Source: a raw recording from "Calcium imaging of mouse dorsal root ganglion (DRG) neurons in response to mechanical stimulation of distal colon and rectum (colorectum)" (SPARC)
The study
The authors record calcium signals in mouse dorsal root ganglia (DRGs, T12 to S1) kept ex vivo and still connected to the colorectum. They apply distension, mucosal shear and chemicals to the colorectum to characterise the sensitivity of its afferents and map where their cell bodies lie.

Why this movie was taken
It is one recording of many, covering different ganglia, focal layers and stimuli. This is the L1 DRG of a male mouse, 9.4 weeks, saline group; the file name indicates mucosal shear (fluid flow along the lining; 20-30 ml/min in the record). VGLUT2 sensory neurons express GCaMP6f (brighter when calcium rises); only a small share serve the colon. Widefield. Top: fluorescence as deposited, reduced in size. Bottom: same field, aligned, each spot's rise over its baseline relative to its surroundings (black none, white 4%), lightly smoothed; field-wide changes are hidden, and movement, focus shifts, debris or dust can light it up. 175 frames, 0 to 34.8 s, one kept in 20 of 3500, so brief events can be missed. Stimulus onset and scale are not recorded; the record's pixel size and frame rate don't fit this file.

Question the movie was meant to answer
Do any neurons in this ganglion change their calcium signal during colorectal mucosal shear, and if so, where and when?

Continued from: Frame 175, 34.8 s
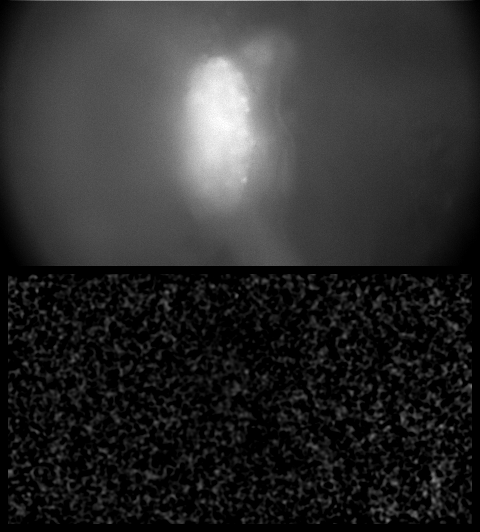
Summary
The L1 ganglion houses the cell bodies of sensory neurons whose peripheral endings may detect flow along the colorectal lining. Spikes reaching a soma can open calcium channels, and GCaMP6f then brightens until pumps and buffers clear the calcium. Throughout the movie nearly all neurons in this focal layer stay at baseline. One cell-sized site at the margin, opposite the resolved somata, is raised at the start, dims by 0.6 s, and doubles to about 1.9% above its surroundings at 1.4 s. It falls to two thirds by 2.0 s, rebounds slightly at 2.4 to 2.6 s, then decays to baseline by about 5.6 s and never returns. The other main change is mechanical. From 1.6 to 1.8 s the root or sheath tissue is drawn toward the ganglion, farthest at 2.6 s; its tip springs back by 2.8 s, and the rest mostly settles by 5.8 s, the outermost material by about 9 s. After some 18 s of calm, a smaller swing, first outward and then toward the ganglion, occurs at 27.4 to 28.4 s without any visible neuronal response. Loose material then creeps until the end.

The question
The movie answers this only partly. One neuron probably changes its calcium, at the ganglion margin in the first 5.6 s, but nothing ties it to shear. Small shifts or defocus of the ganglion do not reproduce its peak, which comes before the sheath moves. It is weak: published work on this preparation counted transients that rose by 3% within 200 ms (PMC6513768), although out-of-focus glow dilutes the signal here. Two other recordings of this ganglion, one labelled shear and one probably distension, show a single flank soma raised by a similar amount at the start and then fading, so early activity is not specific to this stimulus; that soma shows no such rise here. No other responder appears, as at 8.0, 22.8 and 34.8 s. Strong, sustained responses in well-focused somata are therefore unlikely. Unknown shear onset, missed brief events, blurred deep layers and a baseline that could hide steady firing prevent a firm negative.

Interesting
1. The marginal site brightens again at 1.4 s, then falls silent for the rest of the recording. It is probably a neuron firing spontaneously or finishing a response that began before the recording; the small rebound at 2.4 to 2.6 s coincides with a shift of the ganglion and is less secure. Confidence is moderate that it is calcium, low for its cause. All 3500 frames, and repeats with conduction in the nerve blocked by lidocaine, would help.

2. The sheath moves twice: the first movement takes seconds to settle fully, the second about one. I am confident of movement and its direction, but its source is a guess: bath flow, handling, or colonic contraction pulling on the attached nerve. Filming the colon alongside a flow record, then relaxing its muscle with nifedipine while watching only the tissue movement, could separate these; nifedipine also blocks some neuronal calcium channels.

3. The neurons stay quiet through the second movement, although the tissue visibly shifts. They may be insensitive to small tugs, lack colonic targets or respond poorly. Confidence is moderate for the quiet, low for its cause. Nerve stimulation, potassium depolarisation and retrograde tracing from the colon would test this.

